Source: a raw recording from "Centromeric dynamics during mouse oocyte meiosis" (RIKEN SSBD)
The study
The collection holds confocal time-lapses of mouse oocytes in meiosis, on SUMO, PIAS ligases, Sgo2 and PP2A at centromeres, and on centromeric cohesion.

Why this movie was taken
It is one of a set of oocytes expressing tagged SUMO2 or SUMO3, in a conjugatable (gg) or a non-conjugatable (ga) form, apparently to compare where each goes. This oocyte expresses SUMO3 gg, going by the folder name. Green is tagged SUMO3; magenta is not named for this set and is probably H2B-mCherry (chromosomes). No drug or other treatment is stated. It is one of two recordings in the session, probably consecutive parts. Single view, maximum projection of 10 planes 2.7 µm apart, so depth is lost and objects at different heights can overlap. 0.085 µm per pixel, field 30 µm; 112 frames about 6.62 min apart, 0 to 734.3 min from the start of this recording. The meiotic stage at the first frame is not recorded. Whole-field jumps are probably re-centring. Smoothed, gamma 0.8, one fixed contrast per channel, so weak green may be mostly background; bleaching uncorrected; 2 frames are missing and black. The recording was not chosen for what it shows and may be uneventful.

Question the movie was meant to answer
Where is tagged conjugatable SUMO3 relative to the chromosomes, and does its signal or location change over the recording?

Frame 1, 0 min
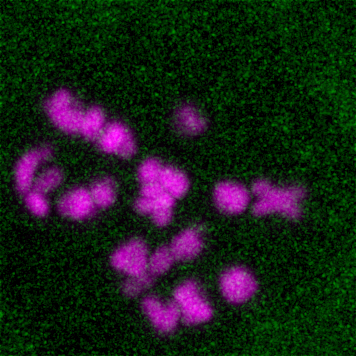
The oocyte appears to be in prometaphase of meiosis I: its chromosomes are fully condensed but scattered, with no metaphase plate. A mouse oocyte carries 20 bivalents, each a pair of homologues joined by chiasmata and by cohesin along the sister arms. Here the chromosome label, probably H2B-mCherry, shows compact bodies, including a cross-shaped one and a curved, perhaps ring-like one, as expected for bivalents; several overlap in projection, so I cannot count all 20. From other work, spindle microtubules gather and bi-orient the bivalents over several hours, then separase cleaves arm cohesin so homologues part, while Sgo2-PP2A protects centromeric cohesin until meiosis II.

SUMO3 is a small protein that E1, E2 and ligases such as PIAS attach to lysines on target proteins through its exposed C-terminal diglycine. The gg form keeps that ability, so the movie asks whether conjugates build up on chromosomes or centromeres as meiosis proceeds.

At this moment, tagged SUMO3 shows no convincing enrichment on chromosomes. Its signal is faint and grainy, somewhat stronger in the surrounding cytoplasm than among the bivalents, and could be largely background. A few pale specks at chromosome edges are too close to noise to call centromeric.

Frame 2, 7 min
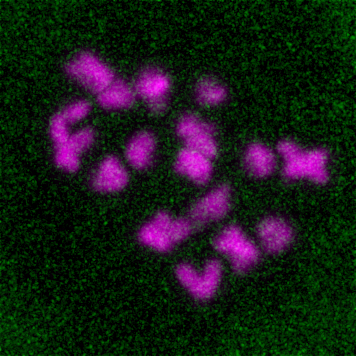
The bivalents are still jostling individually rather than gathering onto a plate, which fits prometaphase I. After discounting a displacement shared by the whole group, probably re-centring or drift, neighbours have shifted by roughly 1 µm or more relative to one another: the end body of a chain of three has pulled clear, and a touching pair now has a gap. This is probably microtubules and chromosome-arm motors pushing on the bivalents while kinetochore attachments are still unstable, although tilting in depth would look similar. The parted pair is more likely two overlapping bivalents than separating homologues, since the cross-shaped bivalent stays intact and there is no coordinated split.

Tagged SUMO3 still shows no repeatable focus on chromosomes. Its dimmer zone seems to have moved with the chromosome group, so part of the faint surrounding signal probably comes from the cytoplasm (tag or autofluorescence), partly excluded from the forming spindle, rather than from the detector alone.

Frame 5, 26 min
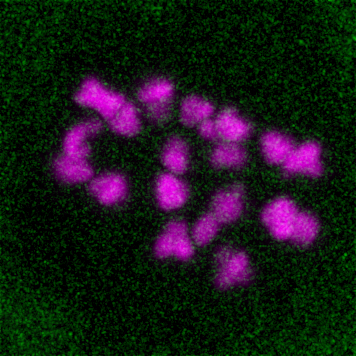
The bivalents are still being repositioned in prometaphase I, and the group is only slightly rearranged: its longer spread stays near 24 µm, while its shorter spread narrows from about 17 to 14 µm and its long axis turns by about 10°. They are not forming a plate. The central chain has broken up over several frames, with one bivalent moving a few micrometres to sit beside an oval neighbour, while two bivalents on the group's edge have come to overlap. This probably reflects microtubules and motors steering bivalents around a forming spindle, although a change in the group's tilt could also narrow the projected spread. The V-shaped bivalent now looks compact and the cross less clear, which fits rotation in depth; no homologues visibly part.

Tagged SUMO3 remains mostly diffuse and weak. One faint speck at the tip of an elongated bivalent appeared late in the interval and is barely visible now. Mouse centromeres lie near chromosome ends, so it could be centromeric, but one speck near noise cannot establish enrichment.

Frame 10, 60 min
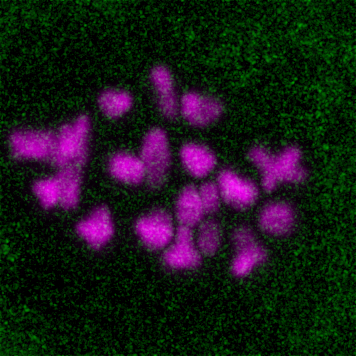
The bivalents remain in prometaphase I: they are still actively repositioned but not congressing. After allowing for a shared drift toward one side, neighbours keep exchanging places. Bivalents in the middle rearrange from frame to frame, most clearly between 46 and 53 min, while on one flank a curved bivalent comes to touch the adjacent pair. Transient microtubule attachments and motor pushing on arms probably drive this, though overlap in depth can mimic contact.

The cross-shaped bivalent is clear again by 33 min and stays joined through 60 min, which supports rotation as the reason it faded and suggests that chiasmata and arm cohesin still hold its homologues. I can resolve roughly 20 bodies now, as expected for unseparated bivalents. The group still spans about 25 µm.

Tagged SUMO3 stays diffuse and weaker around the bivalents than in outer cytoplasm. The tip speck did not persist as a recognisable focus, so it was probably noise.

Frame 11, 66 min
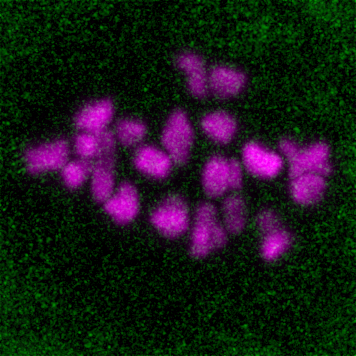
The bivalents remain in prometaphase I, and repositioning over this interval is uneven. After a displacement of about 3 µm shared by most of the group, probably drift or re-centring, many middle bivalents keep their neighbours. The clearest rearrangement is on the flank with the curved bivalent: the clustered bodies there are redistributed, and one formerly isolated compact bivalent has probably moved roughly 4 µm inward, though crowding makes its identity uncertain. At the opposite flank, a round bivalent has closed about 2 µm on the cross-shaped one, and they now touch or overlap.

Such local moves suggest that individual bivalents are still being pulled or pushed by microtubules and motors without stable bi-orientation, although depth changes could contribute. The group still spans about 26 µm, so there is no congression. The cross keeps recognisable arms, with no sign that its homologues part.

Tagged SUMO3 is unchanged: diffuse, weaker around the bivalents, and without a convincing chromosomal focus.

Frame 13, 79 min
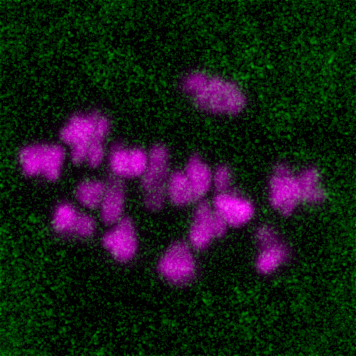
The bivalents remain in prometaphase I, and this interval shows opposing moves rather than congression. Most outer bivalents share a shift of about 1 µm, probably drift, and the following moves exceed it. The brightest oval bivalent travels roughly 3 µm further, leaving the cross-shaped one and coming against a bivalent in the lower middle, with most of its inward move done by 73 min. A bivalent near the separate pair also seems to move inward, leaving that pair isolated. Meanwhile a rounded bivalent beside the lower-middle group moves outward by about 3 µm, mainly after 73 min. Such mixed directions fit unstable kinetochore attachments and arm-pushing motors; the group still spans about 26 µm.

The cross shows four joined arms at 73 min; its wider, two-lobed outline at 79 min is probably overlap with the round bivalent or rotation, not homologue separation.

Tagged SUMO3 remains diffuse and weaker among the bivalents, with no lasting chromosomal focus.

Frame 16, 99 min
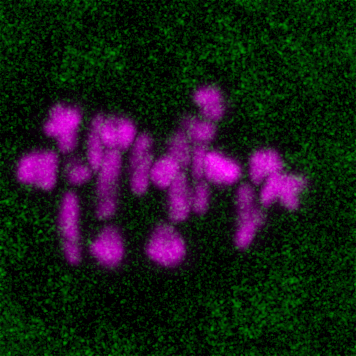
Several bivalents now lie nearly parallel to one another, the first clear sign of a common spindle axis in this prometaphase I oocyte. The change is quick: by 86 min a long bivalent about 6 µm in length appears beside the compact flank group, with other slim ones roughly aligned with it, and more parallel bodies are visible among the middle bivalents by 99 min. Their long axes run across the group's longer spread, as expected if microtubules from opposite poles are starting to pull homologous kinetochores apart while chiasmata and arm cohesin resist. Rotation in depth or end-to-end overlap could produce some of these shapes.

Congression is incomplete: the group still spans about 24 µm, and rounded bivalents remain away from the middle on both sides. The cross shows its joined arms again beside the round bivalent, so its two-lobed outline at 79 min was probably overlap.

Tagged SUMO3 remains diffuse and weaker among the bivalents; isolated edge specks do not establish centromeric enrichment.

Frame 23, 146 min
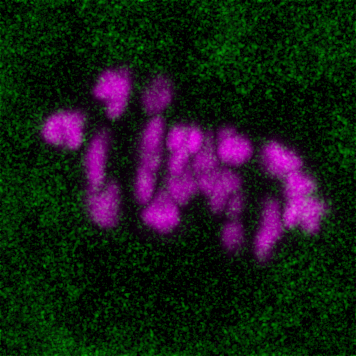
The shared axis seen at 99 min has held, so the spindle probably now has stable opposite poles, although the oocyte is still in prometaphase I. Slim parallel bivalents are clearest at 119 min. By 146 min their axes and the row have tilted together by about 15°, as expected if spindle or oocyte turned as a unit. The broad arrangement may correspond to the prometaphase belt, a ring of bivalents around the early spindle described in other mouse oocyte work.

Alignment is incomplete: the row still spans about 25 µm. The brightest oval bivalent moves outward between 112 and 132 min, then comes back to touch the flank group near the cross. This reversal suggests its attachments are still being corrected. No homologues visibly part.

Tagged SUMO3 repeatedly overlies the two end bivalents more than the middle ones. These lie at the border of its dim zone, so cytoplasmic signal above or below them is likelier than conjugation; no discrete centromeric foci appear.

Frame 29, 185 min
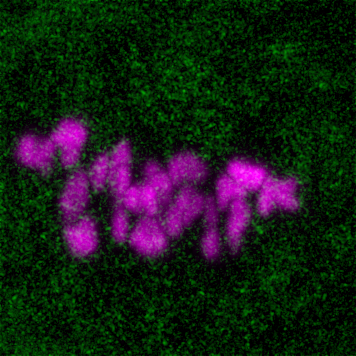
The bivalents remain in prometaphase I, with the spindle axis kept but alignment still being corrected. The clearest event involves a compact bivalent at the base of the column near the separate end pair. It lies against the column at 159 min, moves poleward to leave a gap by 165 to 172 min, and returns to touch it by 185 min. Such a reversible excursion of a few micrometres fits an attachment that is lost or corrected and then remade, though I cannot see microtubules.

A slim bivalent on the opposite flank keeps two lobes joined end to end along the spindle axis from 159 min, about 5 µm long in all. These are probably homologues under tension held by a chiasma. The cross also keeps its joined arms.

The row spans about 24 µm still. Its narrowing along the spindle axis, from roughly 15 to 12 µm, comes only after 179 min, so tilt in depth may explain it rather than congression.

Tagged SUMO3 still forms no chromosomal foci. Its dim zone is less distinct at 185 min, perhaps for the same reason.

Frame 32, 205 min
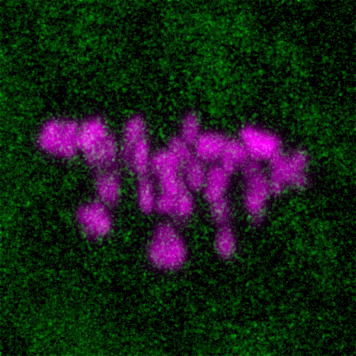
[205 min] The bivalents remain in prometaphase I on the same spindle axis, with some now more extended along it while others still change position. On the flank near the brightest oval bivalent, the slim two-lobed bivalent's lobes move to roughly 3 µm apart, centre to centre, by 198 min, with a dim gap that a faint bridge seems to span at 205 min. This fits homologues pulled harder toward opposite poles while a chiasma and arm cohesin hold them, although overlap of two bodies is possible. Only this pair changes so, which argues against anaphase.

A large rounded bivalent at the base of a middle column moves poleward by about 1.5 to 2 µm between 192 and 198 min and stays apart. Near the separate end, another bivalent moves slightly outward by 192 min, then returns by 198 min. These probably reflect attachment correction. The row still spans about 23 µm, so no tight plate has formed.

Tagged SUMO3 stays diffuse and dimmer around the bivalents, without repeatable chromosomal foci.

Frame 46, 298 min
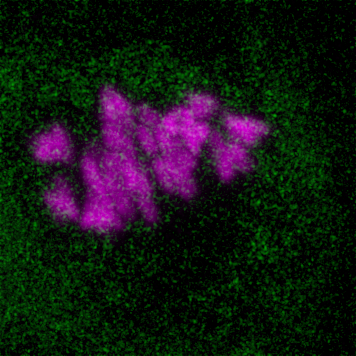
The bivalents are drawing into a more compact group, probably late prometaphase I, but outlying bivalents still prevent a clean metaphase plate. The row shortens from about 23 to 20 µm, mostly by 251 min, when slim bivalents still lie parallel and rounded ones sit at both poleward edges. The large poleward bivalent touches the group from 218 min and is incorporated into it by 284 min, probably through attachment correction. The row also tilts by roughly 20° and its bodies blend together between 251 and 284 min, so rotation in depth may exaggerate compaction.

The isolated lower lobe noted at 205 min is still distinct at 271 min, closer to the group at 278 min, and no longer separate by 284 min; two overlapping bivalents could explain that pair. No coordinated homologue separation is visible.

Tagged SUMO3 over the bivalents stays at or below the level just around them at 284 to 298 min, as it was at 205 min, so the grains there are not enrichment, and none forms a centromere-like focus. Its diffuse signal now ends along a curved border near the group, possibly the oocyte cortex; the spindle may be approaching it, although field shifts prevent certainty.

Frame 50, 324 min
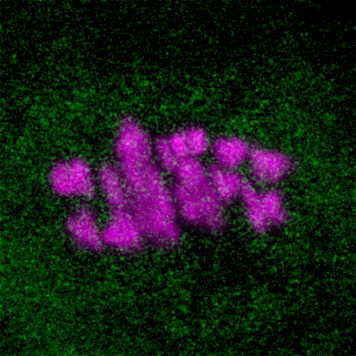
The bivalents remain in late prometaphase I: slim ones in the middle keep a common axis, while rounded ones at the edges still move in and out. The flank that looked fused at 298 min opens by 304 to 311 min into separate bodies along one poleward edge. A two-lobed body there lies against a middle column at 311 min, stands clear of it at 318 min and touches it again by 324 min, probably through attachment correction. The bivalent at the opposite end similarly touches the group at 304 min, then draws away by 311 min. The two lobes lie across the spindle axis, so they are more likely a misoriented bivalent or two overlapping ones than homologues parting.

The row still spans about 20 to 21 µm, so its shortening holds, but the blended look I reported at 284 to 298 min was largely overlap.

Tagged SUMO3 forms no chromosomal foci. Its outer border shifted together with the chromosomes, giving no support for spindle approach to the cortex here.

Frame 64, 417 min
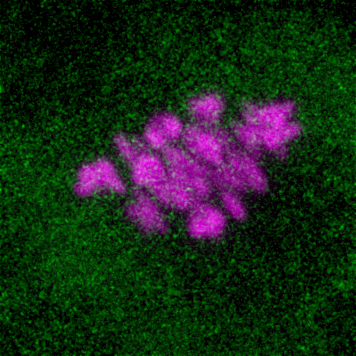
The spindle is probably turning as a unit in late prometaphase I. Between 384 and 417 min the row and the slim bivalents' axes tilt together in the same direction, the row by about 25 to 30°, mostly after 397 min, though whole-oocyte rotation would look the same. Before this, at 357 to 370 min, several middle bivalents are drawn into columns about 5 to 7 µm long, as expected for bi-oriented homologues under tension.

Alignment remains incomplete. Two rounded bivalents stand clear at one poleward edge from 357 to 384 min, nearing the middle again by 404 min, while others remain at the opposite edge. They probably lack stable bi-orientation. The end bivalent still touches and leaves the group, the span stays near 20 µm, and no homologues visibly part. The bright flank cluster splits at 404 min and merges again, suggesting overlap.

Tagged SUMO3 forms no chromosomal foci, but its diffuse signal rises by roughly a third to a half over the interval, over the bivalents and in the cytoplasm alike. Accumulating tagged protein would do this, as would a shallower view of the spindle. Its dim zone extends poleward and appears to tilt with the bivalents, supporting cytoplasmic signal partly excluded from the spindle.

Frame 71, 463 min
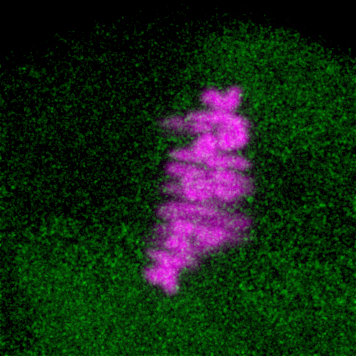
The bivalents now form a narrow, nearly complete plate, so the oocyte is probably at or close to metaphase I. Rounded bivalents still edge the group at 423 min, but by 437 min nearly all lie within one row as slim bodies up to 6-7 µm long along the spindle axis. This is expected of bi-oriented homologues stretched between poles and held by chiasmata. The row narrows from about 12 to 8 µm and stays roughly 18-20 µm long, with small bivalents at both ends.

So many bodies slimming within 7 to 14 min also fits rotation bringing a tilted plate edge-on, so some of the "unaligned" rounded bivalents in my recent notes may have been aligned ones seen obliquely. The row turns by about 55° in projection, and the oocyte border seems to turn with it, favouring rotation of the whole oocyte. Homologues remain joined.

Tagged SUMO3 forms no lasting chromosomal foci; an edge speck at 456 min is gone by 463 min. It stays dim mainly on one poleward side.

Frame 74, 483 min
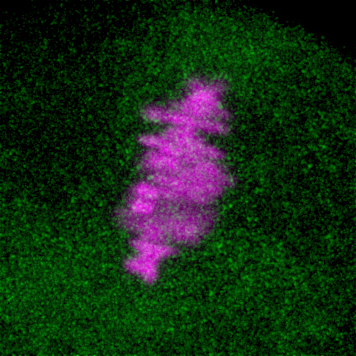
The oocyte is holding its metaphase plate, probably in metaphase I, and its bivalents shuffle within the plate without separating. The row stays about 18 µm long and roughly 8 µm wide, and its tilt barely changes, so the rotation seen earlier has paused. The bivalents remain slim and parallel at 463 to 470 min, but by 476 to 483 min those in the middle overlap into broader shapes, probably through a small tilt in depth. The V-shaped end bivalent draws against its neighbours over the same frames.

A compact two-lobed body, its lobes about 1.4 µm apart, stands out by 476 min and moves about 1 µm poleward relative to the group by 483 min. It may be a bivalent still adjusting its attachments, or two overlapping ones; one such body does not indicate anaphase.

Tagged SUMO3 becomes more evenly dim on both poleward sides, as expected if the spindle partly excludes it. Pale specks at bivalent edges do not persist at recognisable positions, so centromeric conjugates remain unsupported.

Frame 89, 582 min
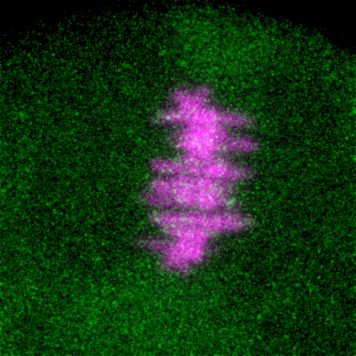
The oocyte holds metaphase I, and its bivalents are now drawn more clearly along the spindle axis. From 529 min slim tips project from a dense equatorial band, and by 569 to 582 min the longest bodies span about 8 to 9 µm, though some may be overlapping neighbours. Mouse centromeres lie near chromosome ends, so the tips are probably centromeric regions pulled poleward while chiasmata and arm cohesin hold the homologues. No gap crosses the plate, so anaphase has not begun.

Some bivalents still adjust: near one end the row opens at 516 min and closes again by 529 min. The two-lobed body is no longer distinct at the poleward edge by 503 min, consistent with realignment or overlap. The plate turns by roughly 10°, probably with the whole oocyte.

Tagged SUMO3 now begins to mark the bivalents themselves. Its level over them, close to that of the nearby cytoplasm at 483 min, is about 1.25 times it by 503 to 509 min and 1.4 times by 582 min, spread along the chromosomes. The chromosome label hardly brightens, so bleed-through is unlikely. Pale specks also lie at several slim tips from 509 min, again at 529 and 549 to 562 min. They suggest extra SUMO3 at some centromeres, but specks are only slightly commoner there than in cytoplasm.

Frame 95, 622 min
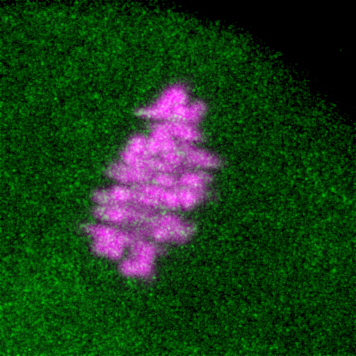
The oocyte is still in metaphase I or only just leaving it: the plate has loosened, but the homologues have not clearly parted. The bivalents stay slim around a dense equatorial band at 582 to 589 min. From 602 min that density breaks into bright patches, which lie on both poleward sides by 609 min, and by 622 min bulky lobes replace many slim tips. This could be separase starting to release arm cohesin, but no continuous gap crosses the plate. The row and the bivalents' axes tilt together by about 15°, along with the oocyte border, so a plate also tilting in depth is at least as likely.

Tagged SUMO3 keeps its new enrichment over the bivalents, at about 1.3 to 1.5 times the surrounding cytoplasm while both rise slightly. It is broad rather than confined to ends. A pale speck at one slim tip near the row's border-facing end is recognisable in most frames, including 615 and 622 min, and specks lie at some other tips and over the chromosome bodies. Conjugates may therefore be building up along the chromosomes, with some centromeric ends probably included. The dim zone on both poleward sides is less distinct, which also fits tilt.

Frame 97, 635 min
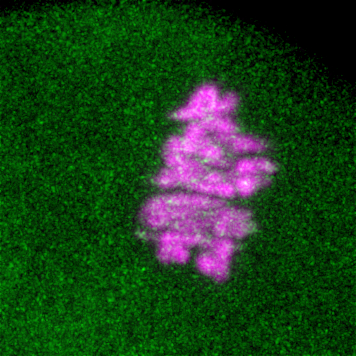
The oocyte most likely remains in metaphase I: its homologues have still not parted, so the loosening at 622 min gains no support as the start of anaphase. A cleft apparent by 628 min runs across the row at 635 min, but it follows the spindle axis, so it separates neighbouring bivalents. Homologue separation should instead open a gap along the equator. Rounded lobes shift along both poleward edges, yet the group's extent along the spindle axis stays near 11 to 12 µm. The row and bivalent axes turn together by about 10 to 15°, so rotation and a plate seen obliquely probably explain much of the reshaping; some bivalent adjustment is possible.

Tagged SUMO3 remains about 1.3 to 1.4 times brighter over the bivalents than around them, and specks are now about twice as dense over chromosome bodies and edges as in cytoplasm. The slim tip near the border-facing end carries one, clearly at 628 min and weakly at 635 min, and a second tip on the same poleward side, near the opposite end, has one in all three frames. SUMO3 therefore sits on chromosomes generally, with some centromeric ends probably included; the signal cannot separate covalent conjugates from bound SUMO3.

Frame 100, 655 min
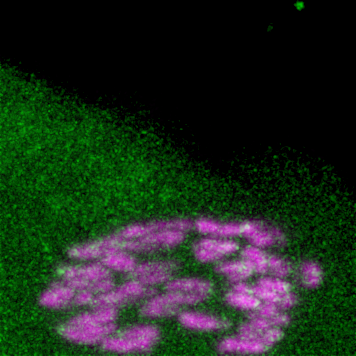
The oocyte has entered anaphase I: its homologues part between 648 and 655 min, apparently within one frame interval. Two sets of slim bodies now lie along the spindle axis, with their midpoints very roughly 10 to 12 µm apart and an irregular gap across the equator. The group's extent along that axis rises from about 12 to 24 µm, including one body beyond a set, too much for rotation alone. Separase has probably cleaved arm cohesin and released the chiasmata, while Sgo2-PP2A should keep sister centromeres joined, which I cannot resolve here.

Segregation is not yet uniform. The border-side set is more compact, several bodies of the other trail toward the gap, and one body lies beyond the compact set. Near that set the oocyte border now forms a low, dim bulge, possibly early polar body protrusion, although the field also shifted.

Tagged SUMO3 is plainly enriched on chromosomes as they reach anaphase: it is about 1.55 times the surrounding cytoplasm at 642 to 648 min, and the two parting sets both keep it at 655 min, at about 1.3 times. Brighter specks at edges and tips lie on top of this broad signal, so centromeric ends may carry more. A non-conjugatable SUMO3 oocyte shows almost no such excess at anaphase, which favours conjugation or a need for it. SUMO3 does not accumulate between the parting sets.

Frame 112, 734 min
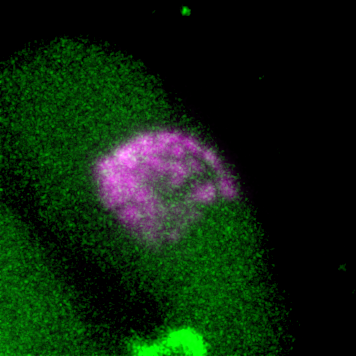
The oocyte completes homologue separation and appears to extrude its first polar body. At 662 min a thin chromatin thread joins the sets. By 668 min they lie roughly 22 µm apart, with a chromosome trailing from the border-side set and another slim one, about 6 to 7 µm long, lagging in between. A fainter strand still reaches the division cleft at 681 min, but its fate is not visible. Dim clefts open between two cytoplasmic masses, so an actomyosin furrow is probably constricting there. The view then keeps only the border-side set, probably the polar body's.

That set flattens against the outer cortex and fuses into a dense arc by 708 min, then becomes a broader, hollow, fainter-centred mass by 734 min. This may be telophase clumping followed by partial chromatin loosening, but a ring-like set turning face-on would look similar.

Tagged SUMO3 peaks on chromosomes at 675 to 681 min, at about 1.6 times the cytoplasm, with a strong focus near the poleward end of the other set at 662 to 668 min; by 734 min the excess has fallen to about 1.25. From 688 min a SUMO3 patch grows at the polar-body side of the cleft, from about 4 to 14 µm² by 708 min. Its place and growth fit a midbody, whose cap faces the polar body in mouse oocytes (PMC10654508). A compact blob in the cleft at 675 to 681 min lies elsewhere and resembles debris outside the cell.

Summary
In meiosis I, the spindle must bi-orient each bivalent while chiasmata and arm cohesin hold its homologues together; separase then releases them. This oocyte begins in prometaphase I with scattered, condensed bivalents. They exchange places for about 80 min, probably through unstable kinetochore attachments and motor pushing on arms. By 99 min slim parallel bivalents reveal a common spindle axis, yet some still move reversibly toward the poles, probably during attachment correction. The row shortens from about 23 to 20 µm by 251 to 298 min, and a nearly complete plate is visible by 437 to 463 min, although rotation may have hidden earlier alignment. During metaphase I the bivalents lengthen along the spindle axis, consistent with tension, and tagged SUMO3 begins to gather on them. Homologues part between 648 and 655 min, and are roughly 22 µm apart by 668 min, carrying SUMO3 with them. Division clefts then form, and one set clumps against the outer cortex, probably in the first polar body, where it appears as a broad, hollow mass by 734 min while a bright SUMO3 patch grows at the cleft.

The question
Yes: tagged SUMO3 changes both place and level. Through prometaphase it is diffuse, excluded partly from the bivalents and presumed spindle (no more than about 1.15 times the nearby cytoplasm, often less). From about 500 min in metaphase I it becomes enriched along the bivalents, reaching 1.4 times at 582 min, 1.55 at 648 min just before anaphase and about 1.6 at 675 to 681 min, then falling to about 1.25 by 734 min. The chromosome label does not rise in step, so bleed-through does not explain it. Diffuse signal also about doubles between prometaphase and anaphase, through accumulation or a shallower view. A second SUMO3 gg oocyte shows the same rise and fall around anaphase, whereas the SUMO3 ga oocyte stays near 1.0 to 1.15 through its division, so the enrichment probably needs conjugation. Specks at slim tips from 509 min hint at centromeres but remain close to noise here. In the second gg oocyte, clear chromosomal spots remain 65 to 105 min after anaphase as the broad signal fades, a stage at which this movie no longer shows the egg's chromosomes. A centromere marker is needed to place them.

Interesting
1. One slim chromosome lags between the sets at 668 min, and a thin strand reaches the cleft at 681 min. This could reflect a faulty attachment or late chiasma release. The lag is fairly certain; its cause and fate are not. Kinetochore and microtubule labels, followed by chromosome counts in the egg, would test this, with untagged oocytes as controls.

2. From 688 min a very bright SUMO3 patch grows on the polar-body side of the division cleft, to about 14 µm² by 708 min. A similar patch or ring forms at the division site in a second SUMO3 gg and a SUMO2 gg oocyte, so it is a real cell structure rather than debris, probably the midbody or its cap, which bulges toward the polar body (PMC10654508). Whether it needs conjugation is open, because the ga oocyte's cleft soon leaves the view. Midbody tubulin or MKLP1 labelling and ga oocytes imaged at the cleft would test this.

3. The presumed polar-body chromatin changes from a dense arc at 708 min to a hollow mass at 734 min. It may be loosening or starting a nucleus-like state, although a ring turning face-on is equally plausible. Three-dimensional imaging with lamin or a nuclear-import reporter would distinguish these, and show whether the egg's set behaves differently.

